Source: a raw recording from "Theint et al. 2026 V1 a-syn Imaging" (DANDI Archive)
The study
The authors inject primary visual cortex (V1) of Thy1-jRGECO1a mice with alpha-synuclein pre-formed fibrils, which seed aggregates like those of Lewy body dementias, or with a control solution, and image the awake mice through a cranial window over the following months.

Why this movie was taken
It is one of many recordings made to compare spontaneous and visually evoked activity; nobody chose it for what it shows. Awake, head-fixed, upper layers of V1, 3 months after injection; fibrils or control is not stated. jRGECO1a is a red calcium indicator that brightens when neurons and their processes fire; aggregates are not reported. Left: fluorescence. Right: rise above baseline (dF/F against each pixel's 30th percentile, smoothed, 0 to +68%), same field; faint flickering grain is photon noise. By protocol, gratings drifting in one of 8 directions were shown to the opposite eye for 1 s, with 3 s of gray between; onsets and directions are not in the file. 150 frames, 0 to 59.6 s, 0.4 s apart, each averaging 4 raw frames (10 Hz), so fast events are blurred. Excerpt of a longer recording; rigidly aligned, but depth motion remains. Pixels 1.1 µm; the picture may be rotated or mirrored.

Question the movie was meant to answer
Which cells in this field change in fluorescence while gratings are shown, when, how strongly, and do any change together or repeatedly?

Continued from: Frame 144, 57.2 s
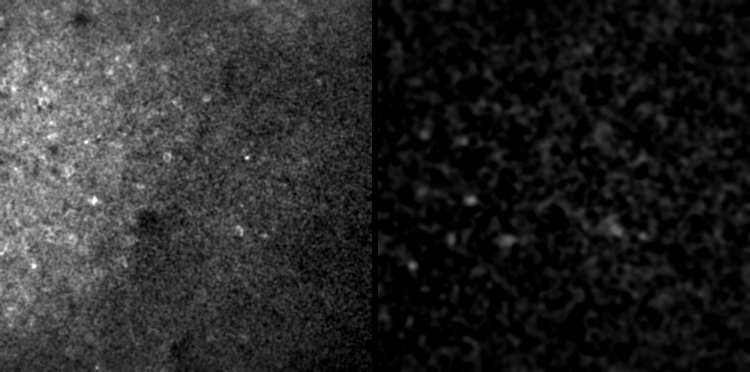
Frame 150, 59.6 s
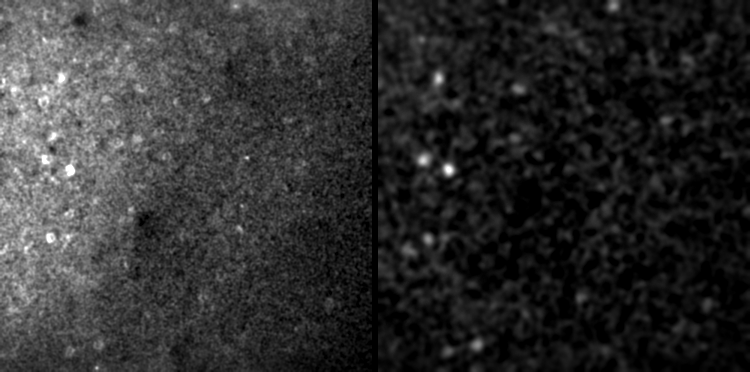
The population hands activity from cell to cell until the excerpt ends, and it begins by completing a relay first seen 32 s earlier. A mid-field neuron leads: its ring is near baseline at 57.2 s, strongly raised and filled at 57.6 s, then a ring again as it fades by 58.4 s, as expected of a short spike burst followed by calcium clearance. At 58.0 s the edge soma and the distant ring rise together, with several others. The same three cells fired in the same order at 25.6 to 26.0 s, following the same crowded-region neuron. Such an ordered return after 32 s, the length of eight gratings, is hard to ascribe to spontaneous firing or to chance refocusing, and is the best evidence here for direction-selective visual drive.

Most of these signals are lost by 58.8 s as different somata appear. Two neurons at the lower margin of the field then overlap for about 1 s.

A crowded-region ring, in view near baseline through 58.8 s, climbs at 59.2 s and is strongest at 59.6 s. Its neighbour rises with it, perhaps through shared input, while a soma below them fades from filled to ring.

The onsets stay staggered, so cells respond at different points of the cycle rather than in one population-wide response. Without logged gratings, no cell can be given a preferred direction.

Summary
Spikes in these V1 neurons admit calcium, which jRGECO1a reports as a rise that fades quickly as the calcium is cleared. Activity is sparse, and small, changing sets of neurons take turns, but the turns are not random: a 4.0 s rhythm runs through the population, and different cells are brightest at different points of it. At least seven somata rise together at 22.4 s and at least eight between 43.2 and 44.0 s; three of the strongest belong to both bursts. Neuropil rises most at 29.6 s. One neuron stays strongly raised from 30.0 to 30.8 s. The quietest stretches are short, at 14.4 to 14.8, 33.6 to 34.4 and 50.0 to 52.0 s. Rapid losses between frames do not need a change of focus, because in Thy1-jRGECO1a mice the signal halves in 0.11 to 0.18 s [PMC6181368]. Fixed landmarks keep their contrast to within about 13%, so depth motion is small, though not excluded. Nothing here shows an effect of alpha-synuclein.

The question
The movie answers this largely. Of 187 bright sites, 58 vary more strongly at 4.0 s than at any other period tested, against about five expected by chance. The same rhythm appears in another grating recording of this mouse and one of another mouse, but not in this mouse's black-screen recording. The activity is therefore tied to the gratings. A relay from 24.8 to 26.4 s, through a crowded-region neuron, the mid-field ring, then an edge soma with a distant ring, recurs from 56.8 to 58.4 s. That is 32 s later, the time eight gratings take, which suggests direction-selective cells and a fixed order of directions. The edge soma and distant ring rise together at 26, 30, 38, 42, 46 and 58 s. The bursts at 22.4 and 44.0 s, 21.6 s apart, do not fit the cycle and may reflect arousal or recurrent input. The largest rises reach the +68% display limit and may be cut off. Without onset times, no cell can be given a preferred direction or called an onset or offset responder.

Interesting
1. Two crowded-side somata raised together at 29.6 and 45.2 s also rise together at 13.2, 17.2, 32.8 and 37.6 s. The lower one comes into view at the same point of nearly every cycle, whatever the direction. It may respond without tuning, or each grating may evoke a small movement that brings it into focus. My confidence in the repeat is high, in its cause low. Volumetric imaging with logged gratings would separate these.

2. A compact spot, smaller than a soma, keeps its place and stays near baseline throughout while somata come and go. It could be a process running in depth, such as an apical dendrite, or a deposit; jRGECO1a itself accumulates in lysosomes in these mouse lines [PMC6181368]. I am confident it persists, but not of its identity. A z-stack and emission spectra would help.

3. The soma that looks filled at 0.0 s has a faint ring at its site at 59.6 s. If it is one cell, the indicator is not permanently filling its nucleus, a sign of poor health that was not seen in the published Thy1-jRGECO1a lines [PMC6181368]. Strong signal, display saturation or depth could explain the filling. My confidence is moderate; repeated z-stacks at rest and during firing would test it.

